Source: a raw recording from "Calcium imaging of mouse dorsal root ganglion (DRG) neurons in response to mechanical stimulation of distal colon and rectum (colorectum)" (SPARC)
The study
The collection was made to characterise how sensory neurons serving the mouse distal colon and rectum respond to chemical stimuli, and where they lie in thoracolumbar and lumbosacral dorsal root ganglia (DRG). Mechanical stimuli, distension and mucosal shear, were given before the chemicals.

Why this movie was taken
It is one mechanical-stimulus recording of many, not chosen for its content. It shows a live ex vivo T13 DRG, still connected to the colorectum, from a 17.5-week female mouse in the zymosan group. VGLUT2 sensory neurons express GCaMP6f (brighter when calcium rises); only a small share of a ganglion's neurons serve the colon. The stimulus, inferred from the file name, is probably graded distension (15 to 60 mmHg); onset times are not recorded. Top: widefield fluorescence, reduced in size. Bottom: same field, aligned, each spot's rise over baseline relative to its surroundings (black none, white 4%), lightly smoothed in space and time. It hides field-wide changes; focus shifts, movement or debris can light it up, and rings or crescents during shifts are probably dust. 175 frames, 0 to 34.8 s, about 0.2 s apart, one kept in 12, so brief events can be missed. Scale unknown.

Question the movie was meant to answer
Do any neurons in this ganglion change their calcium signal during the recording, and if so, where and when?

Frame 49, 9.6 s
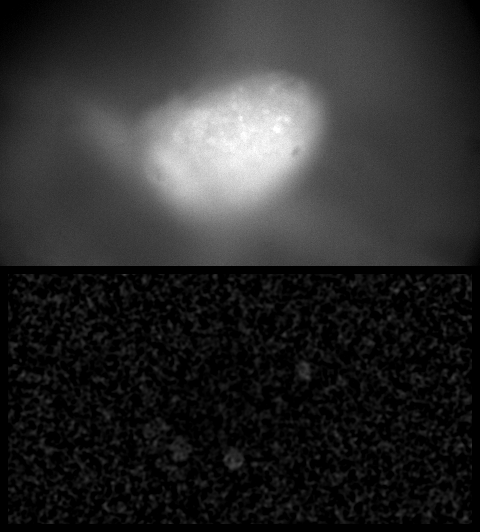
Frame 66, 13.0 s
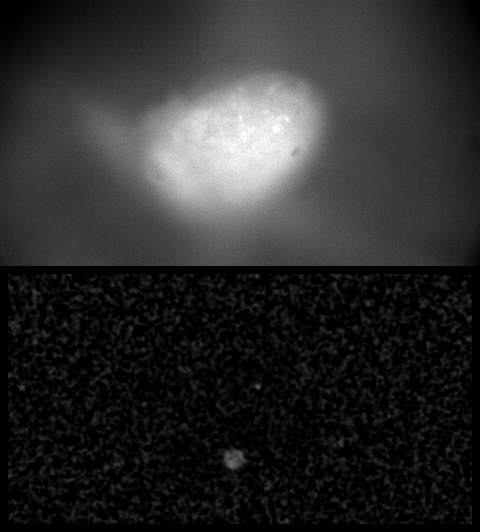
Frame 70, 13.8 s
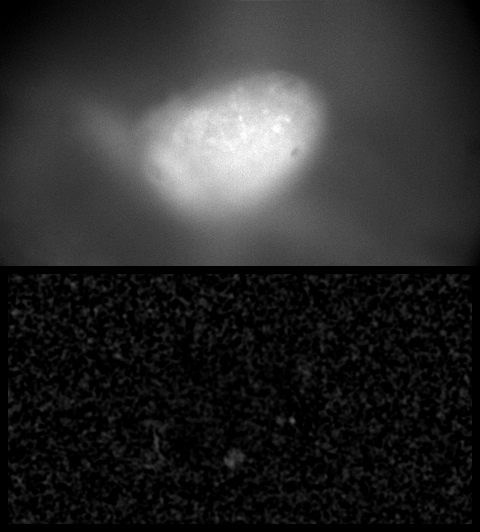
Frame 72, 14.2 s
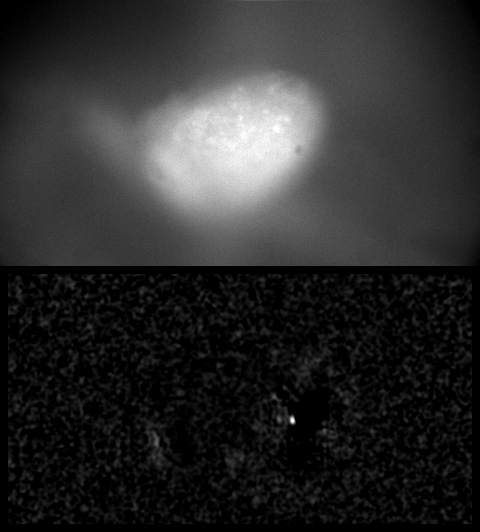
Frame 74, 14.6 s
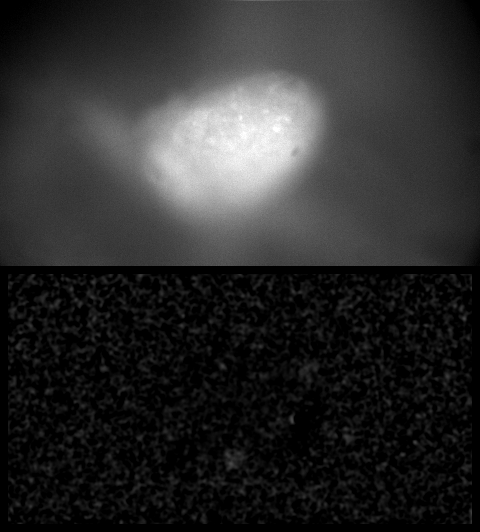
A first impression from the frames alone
Rhythmic neuron grows in amplitude before its intervals shorten, then stops and returns once. The faint point I first flagged as near noise at 8.0 to 8.2 s fits one interval before the 9.8 s event. That would start a series near 8.1, 9.8, 11.4, 13.2, 15.2 and 17.0 s, with steps of about 1.6 to 2.0 s. The spot is barely visible at 9.8 s, clearer at 13.0 s and much stronger at 17.8 to 19.8 s. Event size therefore seems to grow while the interval is nearly constant. Intervals then shorten to about 1 s, an event follows at 21.4 s with at most a trace at 23.0 s, and one isolated event occurs at 27.8 s. Growing bursts on a fixed clock would fit a pacemaker-like membrane or axonal oscillation under rising drive. A rhythmic gut or bath input is the alternative. Zymosan could favour such discharge, but this movie has no control.

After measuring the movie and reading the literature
A sensory neuron's pulse train, probably slow firing
One small cell in one recording of a mouse sensory ganglion gives about ten calcium pulses that get bigger, then closer together, then nearly stop; the pulses are real, but ordinary slow nerve firing explains them as well as any internal clock.

The cause of this train cannot be tested here: there is no spike recording, nerve block, pressure trace, pump record or full-rate file. The one test of cause available, locking to inferred distension steps, came out unresolved. What follows concerns one cell in one run.

The neuron's activity is real. In the deposited fluorescence, re-registered independently of the processed panel, a compact spot brightens ten times between 8.0 and 21.2 s, leaves a trace at 22.8 s and fires once more at 27.6 s. It does not follow image shift, surround or ganglion brightness. The 8.0 s event is nearly a single frame but unlikely to be noise.

The growth is real too. With leftover calcium fitted out, events climb from about 0.8% to 3.2%. Keeping one frame in 12 could distort event size, so I simulated equal events with random sub-frame timing: none of 3000 runs matched the trend. Averaging or excerpting is therefore unlikely to have made it. The excerpt can hide individual spikes, so a large event may be several.

The first reader's order is only partly right. Growth before the intervals shorten rests on two small early events; events 3 to 6 alone show no growth beyond chance (16.5% of null runs). The "clock" is five intervals chosen afterwards. A random train is this regular in 0.2-7.6% of simulations depending on refractory period, before allowing for the other cells, and an automatic peak finder missed two events and gave CV 0.32.

The L5 movie shows four displacement plateaus, matching the published 5 s steps. Placed on this movie they fit moderately (R2 0.58). Seven of ten train events fall in the inferred steps and three in the rests, and signal is not significantly tied to either (p=0.25 and 0.11). The only point against simple pressure coding is near silence in the inferred strongest step. Slow afferent firing with rising, then failing, drive is the simplest account. Published work in this kind of preparation shows transients following single spikes at low rates, though the same paper says distension usually drives faster firing, so the cell may be carrying ongoing activity or may not serve the colon.

The train recurs in 0 of 3 further movies of the ganglion, only one sharing its focal layer. Other cells with repeated slow transients appear in 2 of 5 movies, including a saline animal, so nothing ties this to zymosan. The nearest paper opened, PMC7991386, reports slow single-spike trains; only this cell's growth sequence is left as new.

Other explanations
1. Distension- or gut-driven input (about 22%). For: 7 of 10 train events lie in inferred steps; attached gut. Against: no significant step locking (p=0.25); near silence in the inferred strongest step; no 1.8 s signal in ganglion shift (which may not report colon movement). Rat ripples are 6-14/min against about 33/min here; no mouse ripple rate found.
2. Intrinsic or axonal pacemaker, including injury- or zymosan-related discharge (about 13%). For: five early intervals near 1.8 s. Against: post hoc, threefold interval drift, peak-picking dependence, one run. A zymosan-specific effect is untested; a saline L5 cell also shows repeated slow transients. Nerve block is the needed test and cannot be run here.
3. Focus, motion, dust or pump (about 3%). Against: raw-panel confirmation, stable footprint, no matching shift or surround signal. No pump record exists.
4. Sampling, display or summation alone (about 2%). Against: 0 of 3000 constant-size simulations reproduce the growth.

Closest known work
Nearest: PMC7991386 (opened): same lab, indicator and preparation; slow single-spike trains. What is left as new: one cell's growth in event size before and through a rate increase, not described in the parts read.
PMC6513768 (opened in part): intracellular recording shows transients follow spikes at 1 Hz, resolved to 4 Hz; four-step distension. Differs: lumbosacral, evoked, no rhythm analysis in the parts read.
PMC11017743 (passages): spontaneous DRG transients in inflamed mice, silenced by lidocaine. Differs: in vivo, GCaMP6s, paw and joint.
PMC3791392 (passages): stretch-activated endings in mouse colon with muscle paralysed. Differs: endings, not somata.
PMC6288476 (passages): muscular afferents respond to contraction.
PMC3618275 (passages): rat colon ripples 6-14/min. PMC7040375 (passages): mouse motor complexes below 1/min.
PMC3081829 (abstract only): oscillations and spontaneous discharge in compressed rat DRG. PMC7418536 (abstract only): 2 Hz enteric rhythm.

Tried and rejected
Motion or dust as the cause. Summation alone and sub-frame sampling with equal-sized events. My earlier statement that the timing argues against pressure coding: narrowed, because the circular-shift test is not significant either way (p=0.25 and 0.11). Growth among events 3-6: not above the null. Zymosan-specific effect: not supported, not excluded. Coincidence with other cells near 18-20 s: not tested. Ten literature searches.

